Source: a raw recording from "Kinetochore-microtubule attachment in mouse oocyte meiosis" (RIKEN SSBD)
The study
The authors ask how the stability of attachments between kinetochores and spindle microtubules is regulated in space and time during meiosis I in mouse oocytes, and what Aurora B/C kinases and opposing phosphatase activity contribute.

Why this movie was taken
It is one of a set of raw recordings made to follow Aurora B/C activity on chromosomes in living oocytes. The oocyte expresses an H2B-tagged (histone-tagged) FRET sensor of this activity. The archive says 500 nM AZD1152, an Aurora kinase inhibitor, was added 1.5 h after nuclear envelope breakdown, but the frame of addition is not recorded and this oocyte could be an untreated control. Left: fluorescence, a maximum projection of 5 confocal planes 5 µm apart; green is the donor channel, magenta the acceptor. They are scaled separately, so hue is not a calibrated FRET ratio. Right: transmitted light, middle plane. Field 30 µm, 0.119 µm per pixel; 47 frames about 5.03 min apart, 0 to 231.3 min from the first frame, whose stage is not recorded. Images are smoothed, contrast is fixed and bleaching is uncorrected. Whole-field jumps are probably microscope re-centring.

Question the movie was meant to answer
Does the Aurora B/C sensor signal on the chromosomes change over time or with the inhibitor, and how are the chromosomes arranged meanwhile?

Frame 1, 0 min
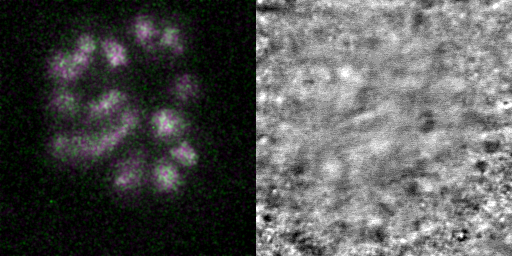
The system is a mouse oocyte in meiosis I, whose task is to separate homologous chromosomes. Its 20 bivalents, homologue pairs held together by crossovers and cohesion, must be captured by a spindle built without centrioles. Aurora B/C, in the chromosomal passenger complex, phosphorylates kinetochore proteins and loosens their grip on microtubules, allowing faulty attachments to be corrected; phosphatases, PP2A-B56 among them in other work, oppose this and let attachments stabilise. The H2B-tethered sensor reports that balance on chromatin: in the widely used design, phosphorylation lowers FRET, raising donor relative to acceptor. AZD1152 should tip the balance toward dephosphorylation, if this oocyte receives it.

The oocyte now looks to be in prometaphase I. Its chromatin is condensed into about a dozen separate bodies scattered over roughly 20 µm around a chromatin-poor interior, with no metaphase plate. Fewer than 20 bodies are resolved, so some bivalents probably overlap or lie outside the sampled planes; the long curved body may be several lying end to end. Transmitted light shows no clear nuclear envelope or nucleolus, only a smoother zone among granular cytoplasm, where a spindle may be assembling. Both sensor channels mark every chromosome, but their mottled balance is mostly noise and gives no kinase level yet.

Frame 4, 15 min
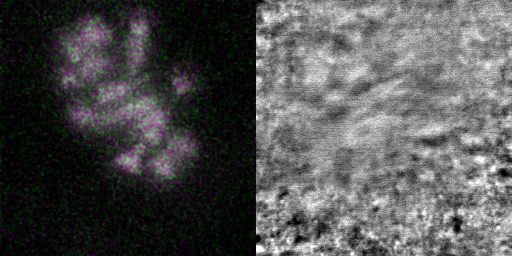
Prometaphase continues as the bivalents draw together and fill the chromatin-poor interior, though they have not yet formed a plate. The long curved chromatin body persists while neighbouring bivalents close up against its end, and separate bodies on one flank crowd into a cluster. The clearest rearrangement comes in the last 5 minutes, when two bodies near the edge give way to a rod about 6 µm long pointing inward. This could be a bivalent under tension or two lined up; the widely spaced planes cannot tell. One bivalent stays apart on the opposite flank.

In other mouse oocytes, bivalents first spread over the surface of a ball of microtubules and then congress as the spindle becomes bipolar, driven by motors and mostly unstable attachments. That probably explains this slow, uneven gathering. Transmitted light shows oblique streaks in the smooth zone, possibly spindle fibres. The sensor's channel balance shows no consistent shift, so neither a change in Aurora B/C activity nor inhibitor addition can be inferred.

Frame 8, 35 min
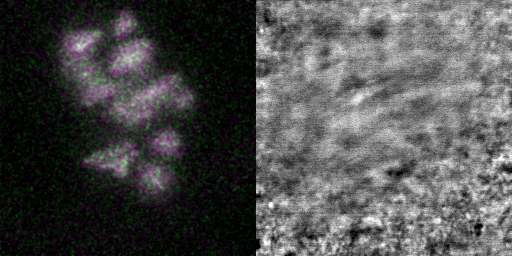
The bivalents are becoming ordered around a common axis, as expected when a ball of microtubules turns bipolar. Several chromatin bodies now lie elongated and roughly parallel, most clearly in the central group from 25 min on, and their direction matches the oblique streaks that persist in transmitted light, which strengthens the case that those are spindle fibres. The chromosome mass as a whole runs roughly across that axis, still about 20 µm long. This could be a loose equatorial belt seen edge-on, an arrangement known from other mouse oocytes before the plate forms.

The outlying bivalent reaches the central group by about 25 min, while a gap opens between that group and the bivalents at one end, so congression remains uneven. Pulling from opposite poles probably stretches some bivalents, but overlap could mimic this. The inward-pointing rod at 15 min did not persist, so it is weak evidence of tension. The sensor still shows no sustained shift in channel balance.

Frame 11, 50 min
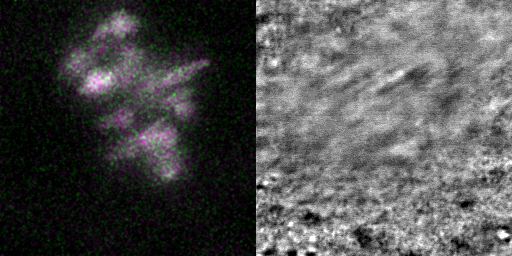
Pulling forces now appear to stretch individual bivalents along the spindle axis before a plate has formed. A chromatin rod in the central group thins and lengthens steadily from 40 min, and by 50 min it reaches about 7 µm, projecting beyond its neighbours toward one presumed pole. It parallels the oblique streaks, now more distinct in transmitted light, so spindle fibres probably pull on one homologue while the crossover holds it to its partner. Two bivalents in line could look similar, but persistence over several frames makes this better evidence of tension than the rod at 15 min.

At one end of the belt, a tapered body pointing the opposite way at 45 min shortens and blunts by 50 min. Such reversals fit attachments that still turn over, as Aurora B/C activity would favour, although rotation could also explain them. The gap beside that end group has narrowed, yet the belt still spans about 20 µm. The sensor balance shows no sustained shift.

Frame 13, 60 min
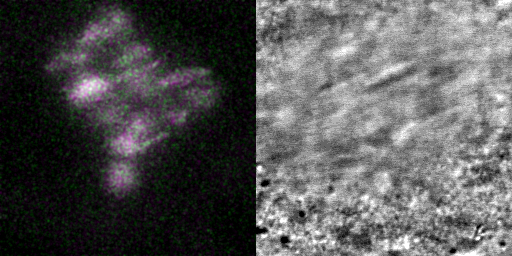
The bivalents are being pulled and reoriented along the spindle axis but are not yet settling on its equator. The thin rod stays extended at 55 min, then becomes broader and less distinct by 60 min, while nearby bivalents shift toward the same presumed pole. On the opposite side, chromatin draws out along the axis, so the set now spreads farther poleward instead of tightening into a plate.

Within the group toward one end, a thin projection points toward one presumed pole at 55 min, and by 60 min another points the opposite way. Bivalents probably gain and lose pull as attachments turn over, though rotation or different chromosomes entering the projection could explain the switch. The endmost body rounds up and stands more apart, perhaps one bivalent viewed end-on or under little axial tension.

The sharpest transmitted-light streak overlies central chromatin, so it may be a chromosome, weakening the earlier fibre reading. The sensor's channel balance shows no sustained shift.

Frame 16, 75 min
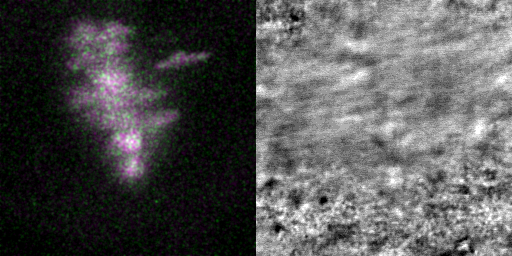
Congression now gains ground: most bivalents move back toward the spindle equator, narrowing the main chromatin mass along the axis from about 16 µm at 60 min to roughly 11 µm, while it still runs about 19 µm across. At 70 min three parallel rods lie displaced toward the same presumed pole. By 75 min two have largely merged with the belt or remain only as short projections, so those bivalents probably slid or were pulled back as attachments turned over, although movement in depth could hide some.

One rod stays behind, about 6 µm long with a clear gap from the belt. Its stretch suggests that its homologues are pulled toward opposite poles even off the equator, perhaps unevenly, so tension and alignment are separable here.

Rods and transmitted-light striations turn together to a shallower angle, and the striations extend beyond chromatin. This restores some support for spindle fibres and suggests the whole spindle is rotating. The sensor balance shows no convincing shift; brighter central chromatin probably reflects crowding.

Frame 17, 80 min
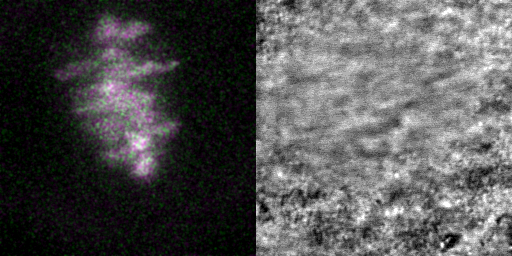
The off-equator bivalent appears to have congressed: the rod left behind at 75 min is now joined to the belt, its outer tip having moved about 5 µm toward the equator relative to the endmost chromatin. It keeps its axial orientation and most of its length, so it was probably drawn in while still under tension rather than released and recaptured. In other mouse oocytes, sliding along microtubules and a shifting balance of poleward pull can both do this; 5-minute sampling cannot separate them.

Alignment is still incomplete. A thin chromatin arm now extends toward the opposite presumed pole at nearly the same level, perhaps another stretched bivalent, and short projections leave both faces of the belt. The group at one end becomes more compact and separates from its neighbours. Striations persist roughly parallel to the rods, supporting a bipolar spindle. The sensor's channel balance shows no convincing shift, so this movement gives no evidence of inhibitor action.

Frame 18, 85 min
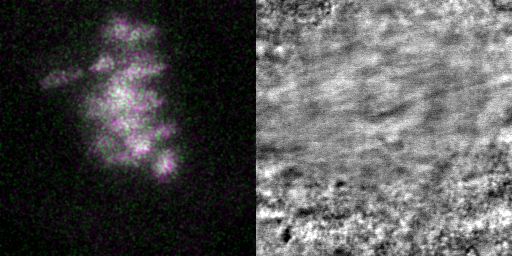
Congression is still reversible: one bivalent settles into the belt while another is drawn off the equator. Where the thin arm lay at 80 min there is now a detached rod about 5 µm long, its outer tip some 2 to 3 µm farther toward that presumed pole and a clear gap separating it from the belt. A compact body sits at the belt's face in line with the rod, so the rod may be a distinct, stretched bivalent or one part of a longer pair or chain drawn apart. It stays elongated and roughly axial, so opposing pull probably continues while the poleward forces are unequal.

On the opposite face, the bivalent that rejoined at 80 min has sunk in further, its projecting tip shortening by about 2 µm. The endmost body moves a similar distance toward that side's pole and rounds up, perhaps with little axial tension or seen end-on. Opposite movements within one spindle argue against simple drift and fit attachments that are still adjusting. Striations persist along the presumed axis. The sensor's channel balance shows no consistent shift; coloured edges on moving chromosomes may be channel offset.

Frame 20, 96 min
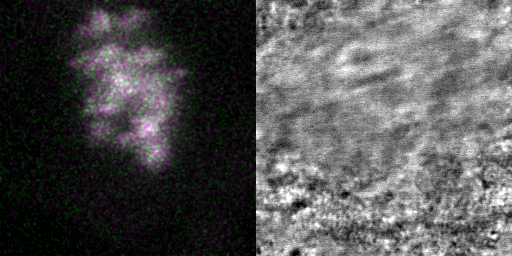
The stray bivalent's fate is uncertain, while the rest of the set remains a loose belt rather than a plate. At 91 min the off-equator rod is still near its previous level but faint and blurred, and by 96 min it is no longer visible there. Fading in place suggests it moved between or beyond the sampled planes, perhaps as the spindle rolled. It may have congressed instead, since a new point projects from the nearby belt face at 96 min, but the 5-minute gaps leave that unproven.

On the opposite face, the endmost bivalent, still distinct at 91 min, is joined to the belt's corner by 96 min. The group at the other end closes up, then reopens into two bodies, with its gap from the belt intact. A chromatin-poor hollow clears within the belt at 91 min and persists, fitting bivalents arranged around a central spindle and seen at a tilt. The sensor's channel balance shows no consistent shift.

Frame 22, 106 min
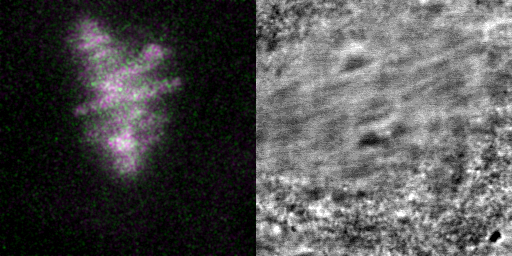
The bivalents join into a more continuous belt, but it does not become lastingly narrower because some are again stretched poleward. By 101 min chromatin bridges the gap that had set one end group apart, the central hollow has closed, and the set shortens slightly along the spindle axis, from about 12 to 11 µm. By 106 min new arms have brought that spread back to about 12 µm, and the set forms a tapering column about 18 µm long. A ring of bivalents turning edge-on would produce the closed belt, so spindle rotation may contribute as much as true congression.

Two arms sharpen on one face, roughly parallel to the striations that extend beyond the chromatin, strengthening the case for a bipolar spindle. One probably grows from a point already present on that face at 96 min. By 106 min it lines up with a projection on the opposite face, spanning about 12 µm, too long for the single rods seen earlier and probably two or more bivalents in line. The other ends in a rounded tip, perhaps a bivalent under uneven pull. The sensor's channel balance shows no consistent shift.

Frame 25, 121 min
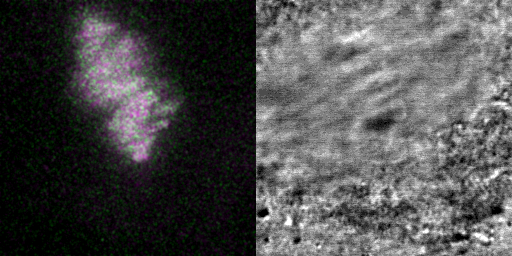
The bivalents are now settling closer to the spindle equator, as poleward excursions become shorter and fewer. By 111 min both long arms of 106 min have shortened into the belt, so the 12 µm line was a brief alignment of separate bivalents. New projections then appear on opposite faces nearer one end. The one on the far face shortens by 116 min and is gone by 121 min, leaving only a few short, parallel rods on the other face. The endmost group, set apart at 111 min, rejoins the belt.

The result is a band about 18 µm long lying roughly perpendicular to the striations, now clearer within the smooth zone, as expected of a plate forming across a bipolar spindle. Poleward pulls on the homologues are probably becoming more balanced, though blur or rotation could hide gaps. A notch still offsets the two halves, so alignment is incomplete. The sensor's channel balance shows no consistent shift, so the tightening cannot be tied to lower Aurora B/C activity.

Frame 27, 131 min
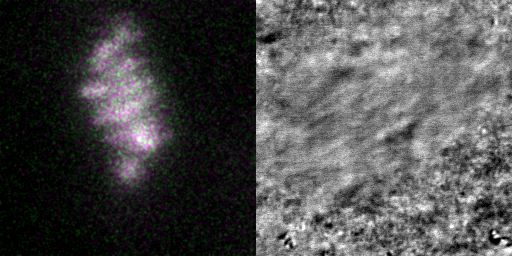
The bivalents hold a loose metaphase-like belt, but it has not tightened further and individual chromosomes still adjust along the spindle axis. The short rods on one face fade to faint projections at 126 min and are lost by 131 min, probably drawn in or moved out of the sampled planes. Meanwhile several bivalents in the larger half resolve as parallel rods, most clearly at 126 min, and one at the far end is about 6 µm long by 131 min. Their shared direction, close to that of the striations, fits bivalents with homologues pulled toward opposite poles.

The notch between the halves largely fills by 131 min, but the belt now crosses the striations obliquely, its ends apparently offset toward opposite poles, and the endmost bivalents bulge out beyond a narrow neck. The trend toward the equator noted at 121 min has therefore stalled, though spindle tilt could contribute. A spot near that neck brightens in both sensor channels, probably from overlapping chromatin, so it gives no evidence of changed Aurora B/C activity.

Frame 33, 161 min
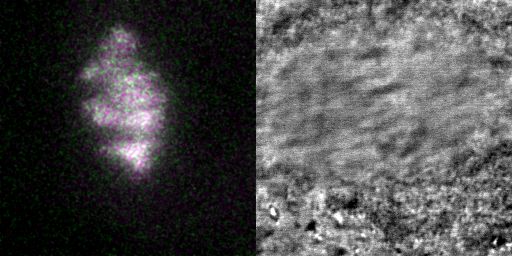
The bivalents are now held in a loose metaphase-like arrangement: most are oriented along the spindle axis, but they are not yet level at its equator. From 136 min parallel rods cross much of the belt. Their shared orientation over several frames suggests that many homologue pairs are under opposing pull, with their crossovers intact; no separating homologue sets are visible. The striations crossing the belt settle at a somewhat shallower angle than at 131 min, closer to perpendicular to it, but those beyond the chromatin vary without a trend. Spindle tilt may therefore explain some of the obliqueness at 131 min, but a steady rotation of the whole spindle is not shown.

The belt does not tighten overall. A pointed arm reaches about 2 µm from one face at 136 min and has withdrawn by 141 min; on the other face two bivalents project about 2 µm at 156 min and have drawn back by 161 min. The endmost group merges with the belt at 141 min, then stands apart from 151 min by a gap parallel to the rods, which suggests sideways splaying rather than lost alignment. The sensor's channel balance shows no convincing shift, so this order gives no evidence of inhibitor action.

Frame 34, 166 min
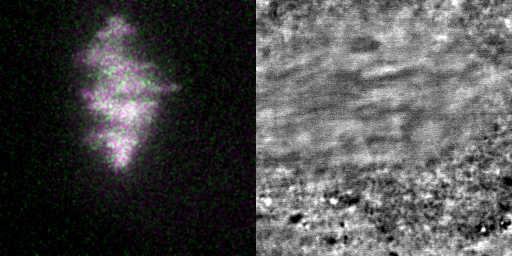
Poleward excursions resume as one bivalent is drawn out of an otherwise stable belt. By 166 min a thin chromatin arm with a small rounded tip reaches about 2 to 3 µm beyond the belt's face, where at 161 min the edge was blunt. The arm runs nearly along the striations and stays joined to the belt, so probably one homologue, or a whole bivalent, is being pulled harder toward that pole while its neighbours hold position. A chromosome rotating into view could look similar, and one frame cannot show whether the pull will last.

The endmost group moves back against the belt as chromatin partly fills the gap beside it, which supports reading that gap as sideways splaying. Belt and striations turn together by several degrees and become more distinctly perpendicular, as expected if the whole spindle rotates with its chromosomes. The belt remains about 18 µm long, with no homologue separation and no convincing change in the sensor's channel balance.

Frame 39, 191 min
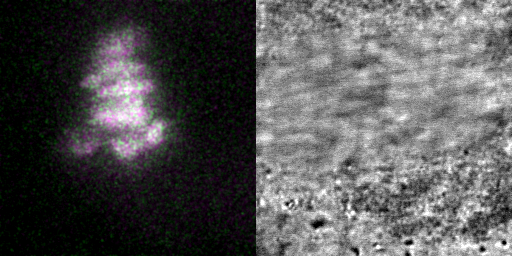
The belt stays organised across the spindle, but it first bends and then loses ground at one end as bivalents there are pulled off the equator. At 171 min it bows, both ends lying about 1.5 µm nearer one pole than its middle, and it is straighter by 176 min, so groups of bivalents can shift together under unequal pull. An arm still projects from the face that carried one at 166 min, but farther along the belt, so it may be the same bivalent sliding sideways or a different one. It is gone by 176 min, and another short arm shows only at 181 min, so each pull is brief. Rods cross most of the belt, clearest at 181 and 191 min, probably bivalents under opposing pull. A small body leaves one face at 186 min and has largely rejoined by 191 min.

At the belt's other end, chromatin begins to project at 186 min. By 191 min a dim body stands apart, reaching about 3 µm beyond that face, while a brighter one bulges from the opposite face. Two bivalents pulled unequally toward opposite poles would explain this. Homologues of one bivalent separating early cannot be excluded, but the intact rods elsewhere argue against general anaphase. The belt shortens from about 18 to 15 to 16 µm, perhaps partly by rotation. The displaced body's acceptor-weighted appearance is too dim to show reduced Aurora B/C activity.

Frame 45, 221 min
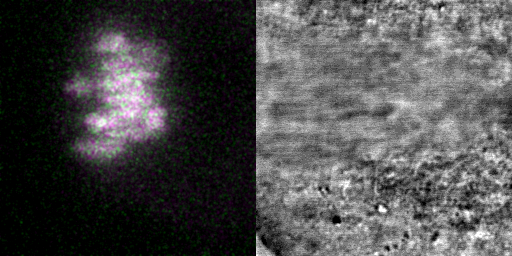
The spindle corrects one misalignment while another bivalent makes a long but reversible excursion. The dim body displaced at 191 min retracts by 196 min and has merged with the belt by 201 min, which weakens the possibility of early homologue separation there. A small body then leaves the same face nearer the belt's other end, first as a bulge at 201 min and by 206 min on a thin neck. It moves about 3 µm poleward in 10 minutes, is detached at 211 min, and is again close to the belt by 221 min. Its return fits a whole bivalent, or a homologue still tethered to its partner, under a changing balance of pull.

Meanwhile the bright body on the opposite face stays put, and rods at its end extend poleward from 216 min. The belt, still about 15 µm long, is looser and shows no anaphase. Attachments probably remain adjustable, but the sensor's channel balance shows no convincing shift that would tie this to Aurora B/C activity.

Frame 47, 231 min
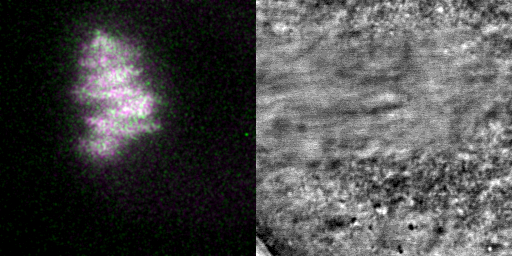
The spindle recovers its stray bivalent and ends the recording in a metaphase-like state without anaphase. The small body beside one face dims and moves closer at 226 min, then joins the belt by 231 min as chromatin fills the gap. Completing its return supports a whole bivalent, or a homologue still tethered to its partner, rather than a permanently separated one. Several chromatin rods still cross the belt along the striations, probably pairs under opposing pull.

Alignment remains imperfect: by 231 min the opposite face has a central bulge and a thin arm projecting toward its pole, with a new notch across from them. The belt is still about 15 µm long.

Across the movie, bivalents progress from scattered prometaphase to a loose belt, with repeated reversible excursions that suggest attachments stay adjustable. The sensor's channel balance shows no convincing sustained shift, so neither a fall in Aurora B/C activity nor AZD1152 treatment can be inferred.

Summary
In meiosis I, the oocyte's spindle must capture 20 bivalents and pull their homologues toward opposite poles. Aurora B/C loosens kinetochore–microtubule attachments, while phosphatases let them stabilise. At 0 min the condensed bivalents lie scattered over about 20 µm, as in prometaphase. By 35 min many are elongated along a shared axis, and by 50 min one rod reaches about 7 µm, probably under opposing pull. Poleward spreading peaks at 55–60 min, at about 17 µm along the axis. Congression then narrows the main mass to about 11 µm by 75 min, although single bivalents still leave and return between 75 and 96 min. From 106 to 121 min the bivalents settle into a continuous belt about 10 µm deep, roughly perpendicular to the presumed spindle fibres by 121 min. From 136 min parallel rods cross much of it. Alignment never becomes tight: the belt bows at 171 min, and single bodies are drawn poleward around 166, 191 and 206–211 min, then recovered. The movie ends at 231 min with a belt about 15 µm long, imperfectly aligned and without anaphase.

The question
The movie answers it partly. The arrangement is clear: scattered bivalents (0 min), axial stretching and poleward spread (60 min), a loose belt (96–121 min), then a metaphase-like belt with parallel rods (161–231 min). The sensor shows no convincing change: averaged over all chromatin above local background, the displayed acceptor-to-donor balance stays within about 3% of its mean. In another oocyte of this set (L11) it roughly doubles over the first 50 min. A rise is the direction expected when this type of sensor loses phosphorylation [PMC4798973], though treatment is undocumented there too. Both channels brighten about twofold here, mostly as chromatin crowds together, so bleaching did not dominate. Other work finds Aurora B/C activity falling toward metaphase I [PMC5733479]; a whole-chromatin average in separately scaled channels could miss a modest or kinetochore-restricted fall.

The chromosomes add a hint. The three other oocytes opened from this set keep their bivalents scattered for most of the recording, and two then segregate with stretched chromatin between about 160 and 190 min. High doses of Aurora B inhibitors cause misalignment and premature segregation in other oocytes [PMC4534787]. This oocyte aligns loosely and does not segregate, so strong inhibition is unlikely, but neither addition nor control status is documented. Calibrated ratios per chromosome, with treatment records, would settle it.

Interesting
1. Bivalents leave and rejoin the belt late (166–176, 186–201 and 201–231 min). Attachments may stay adjustable after most bivalents align. I am fairly sure of the excursions, less of the cause: depth sampling is coarse, and chromosomes also move in and out of alignment when Aurora C is impaired [PMC3937256], so excursions alone do not report kinase level. Dense 3D kinetochore tracking with and without Aurora B/C inhibition, plus cold-stable fibre assays, would test this.

2. Some bivalents look stretched while off the equator (75–85 min), and one apparently moves in without losing its stretch. Tension may therefore precede alignment, with unequal poleward pulls setting position. Confidence is moderate, since two bivalents in line could mimic one. Labelled kinetochores would give homologue separation against distance from the equator; severing one fibre by laser would test the pull.

3. A chromatin-poor hollow at 91–96 min closes by 101 min. Bivalents may form a ring around a central spindle that then tilts edge-on or fills in. Confidence is low to moderate. Fine z-stacks with labelled tubulin and poles would separate rotation from true congression.

